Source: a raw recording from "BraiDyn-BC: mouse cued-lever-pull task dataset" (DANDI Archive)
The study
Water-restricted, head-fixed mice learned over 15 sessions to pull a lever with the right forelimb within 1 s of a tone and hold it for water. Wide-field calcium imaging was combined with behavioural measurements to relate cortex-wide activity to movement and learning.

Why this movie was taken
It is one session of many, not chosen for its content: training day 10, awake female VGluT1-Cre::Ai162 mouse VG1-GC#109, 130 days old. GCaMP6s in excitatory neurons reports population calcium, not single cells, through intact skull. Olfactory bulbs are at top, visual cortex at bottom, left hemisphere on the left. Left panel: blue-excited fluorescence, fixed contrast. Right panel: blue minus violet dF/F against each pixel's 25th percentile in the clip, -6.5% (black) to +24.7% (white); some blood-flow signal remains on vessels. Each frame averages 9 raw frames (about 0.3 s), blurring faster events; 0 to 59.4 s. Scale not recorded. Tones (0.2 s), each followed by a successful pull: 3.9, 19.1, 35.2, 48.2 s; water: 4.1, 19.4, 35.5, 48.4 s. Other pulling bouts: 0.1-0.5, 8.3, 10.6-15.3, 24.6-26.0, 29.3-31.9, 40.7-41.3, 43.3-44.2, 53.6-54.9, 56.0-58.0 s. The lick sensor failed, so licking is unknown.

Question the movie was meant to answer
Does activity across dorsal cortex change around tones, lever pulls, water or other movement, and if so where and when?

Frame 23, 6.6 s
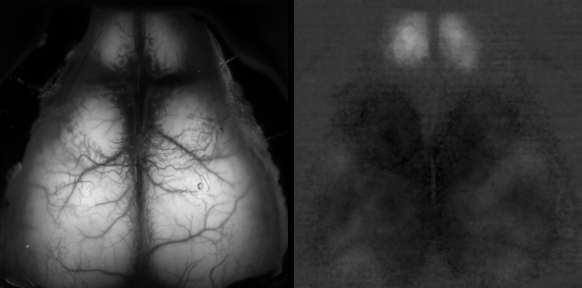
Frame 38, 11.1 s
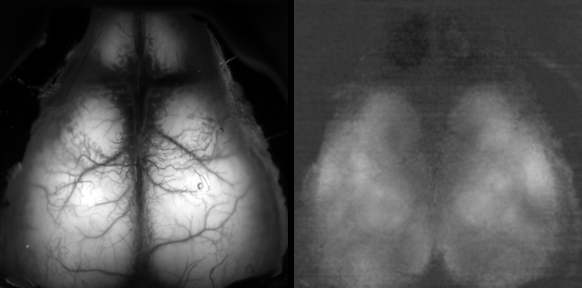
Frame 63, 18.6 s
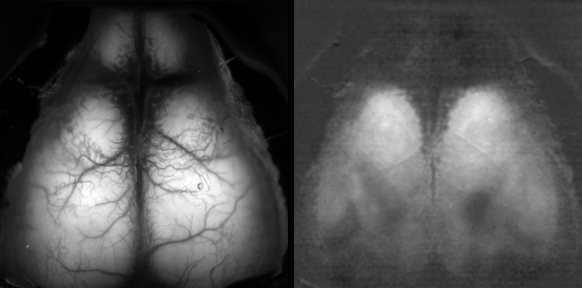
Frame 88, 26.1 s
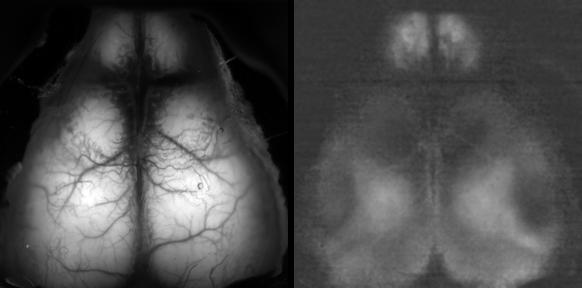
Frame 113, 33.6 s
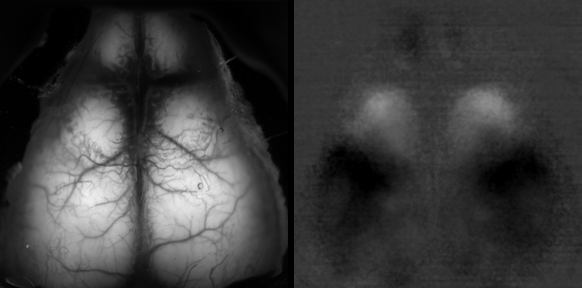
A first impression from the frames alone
A left medial frontal patch dips further than the right in most pulling bouts. Seen: while lateral and parietal cortex are high during or just after pulling, medial frontal cortex is low. The left side often forms a compact, darker patch than the right (4.8, 11.1, 15.0, 20.1, 21.9, 44.1, 49.2, 50.7, 54.3 s). The notes mention the left side only at 43.8 s. Most of the cortical pattern is near-symmetric, and this recurring asymmetry lies opposite the working right forelimb. Inference: excitatory cells in left secondary motor cortex may be quietened while the right limb pulls, perhaps as a movement plan is cleared or through local inhibition. Alternatives: dense vessels over right medial frontal cortex could mask an equal dip, or residual blood-volume signal could be lateralised.

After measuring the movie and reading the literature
Left frontal patch stays dimmer during pulling
While one mouse pulled a lever with its right paw, a patch of left frontal cortex was about 1% dimmer relative to its right twin than at other times, but in that movie the gap is fully accounted for by how active the back of the cortex was, so a special quietening of the left side is not shown.

When this mouse pulls, parietal and lateral cortex brighten while medial frontal cortex falls away. This is mostly bilateral: mirrored patches in front of the oblique vessel follow one another at r = 0.97. On top lies a small difference. Left minus right is negative in 8 of 9 cited frames, clearly in 7, and absent at 11.1 s. Pulls shift it by -1.16% dF/F, more than any of 180 circular shifts, in 11 of 12 bouts. It is not confined to the patch: lateral somatosensory, visual and retrosplenial cortex also favour the right.

Days 6 and 13 of this mouse show -1.49 and -1.93, same side and place. Three other mice share the sign, significant in one.

Is it quietening of left motor cortex by right-limb pulling? The decisive test, a switch of limb, cannot be run. What can be tested mostly speaks against it. In the main clip, a model with parietal activity and a pull term leaves a pull term of zero (-0.00, CI -0.74 to +0.72); the difference follows posterior activity instead. That slope excludes zero in 3 of 3 sessions of this mouse, with subtraction or with regression correction, and in quiet frames alone. In 5 of 6 clips the left patch rises in pulls relative to quiet, less than the right, so suppression is the wrong word.

Results against this reading: day 6 keeps a pull term of -0.98 and one other mouse -0.69, the first vanishing and the second persisting under regression; the other mice show no reliable activity slope; on days 6 and 13 pull frames are more asymmetric than quiet ones at matched activity; and the main clip has almost no active quiet frames.

Blood flow matters. In the main clip blue alone gives only -0.45 (p = 0.30), and the right violet channel swings 1.7-fold more; on day 13 blue alone gives -1.95 without a violet difference. Shading by right-side vessels is plausible, since widefield pixels mix light widely, but another mouse with a dimmer right patch lacks the effect. The cause is therefore untested.

The best account is a left-right imbalance in this one mouse that scales with general activity. A small pull-specific deficit is not excluded. The source-paper passages read describe rapid recovery of secondary motor cortex after pull onset but no side comparison. Nearest known is reduced bilaterality of M2 during task engagement; only the small signed difference is left as new.

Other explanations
1. Pull-linked relative deficit in left M2, contralateral to the working limb (about 0.17).
For: same sign in 6 of 6 clips, 4 mice. Pull term excludes zero in 2 of 6 clips with the corrected signal (day 6 -0.98; VG1-GC#85 -0.69) and 1 of 6 with regression (VG1-GC#85 -0.81).
Against: pull term is zero in the main clip and not significant in 4 of 6. Against strict quiet the left patch rises in 5 of 6 clips (+0.35 to +3.19), so it is a smaller rise, not suppression; in the main clip both sides fall (-3.11, -1.92). Pulling is confounded with body movement, licking and reward.

2. Residual blood-volume or oxygenation signal after direct violet subtraction (about 0.17 as main cause; likely contributes in the main clip).
For: main-clip blue alone is -0.45 (p = 0.30), violet difference +0.71; right violet swings 1.7-fold more. On day 6 the violet difference itself is -1.04 (p = 0.01). Day-6 pull term disappears under regression (-0.98 to +0.13).
Against: day 13 gives -1.95 in blue alone with violet -0.03; regression keeps -0.94, -1.93, -0.81 (p 0.06, <0.01, 0.17). Frame-by-frame correlation with the violet difference is weak (-0.23, -0.08, -0.01). Blue also carries blood signal, so it is not a clean control.

3. Mirror or anatomical mismatch (about 0.05 as sole cause).
For: own-minimum discs give -0.63.
Against: the sign survives 28 of 30 disc shifts, and own-minimum discs still give -0.95 and -0.79 in the other sessions.

4. Noise or display scaling: rejected by circular shifts; change is measured within pixels, so a fixed baseline offset cancels.

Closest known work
Nearest: PMC6510533 (opened, keyword passages). Wide-field imaging in a visual task: activity is largely bilateral, but M2 is less bilateral during task engagement. Same: M2 hemispheres part company in a task. Differs: correlation, not a signed difference, and not a one-limb pull. Left as new: only a small signed left-below-right difference in posteromedial M2 during right-limb pulling, well supported in one mouse and not separated from general activity.

PMC12307678 (opened in part): same dataset; rapid MOs return to baseline; no left-right comparison in the passages read.

PMC9671502 (opened, keyword passages): right-paw self-initiated lever pulls; plots left-hemisphere ROIs and decodes from bilateral components; no left-right M2 comparison in the passages read.

PMC7647397 (opened, keyword passages): simulations show widefield light mixing over about 1 mm or more, and effects of vessels. Only makes optical mixing possible here.

PMC12119086 (opened, keyword passages): blood vessels alter apparent fluorescence and isosbestic correction can be hard to do accurately. A caution, from two-photon work.

PMC8285666 (abstract opening only): transient reduction in orofacial sensorimotor cortex in a delayed lick task; different area and no laterality seen in the opening.

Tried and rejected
- Noise: 0 of 180 circular shifts matched.
- Fixed baseline offset, display scaling: within-pixel change used, saturation negligible.
- Wrong mirror axis: 28 of 30 disc shifts keep the sign, though own-minimum discs halve the effect.
- Locally dark vessel pixels: avoiding them keeps -0.88 of about -1.1. Diffuse shading is not removed by this, but the mouse with the dimmest right patch (ratio 0.61) lacks a reliable effect.
- Violet subtraction alone: day 13 shows the effect in blue alone; not excluded as a contributor on days 10 and 6.
- Whole-hemisphere imbalance as the entire story: patch exceeds hemisphere by 0.79-1.00 in this mouse.
- Pull-specific term: zero in the main clip, significant in 2 of 6; not generally established.
- Could the processing produce it? The 0.3 s averaging and one-minute excerpt hide onset timing and limit quiet frames; direct violet subtraction and the 25th-percentile baseline can alter size; averaging alone would not create a constant side over three days. There is no depth projection, but each widefield pixel mixes light from depth and neighbours. Violet was rebuilt from 8-bit panels.
- Other limits: discs in other mice placed by eye; frames autocorrelated; six clips.

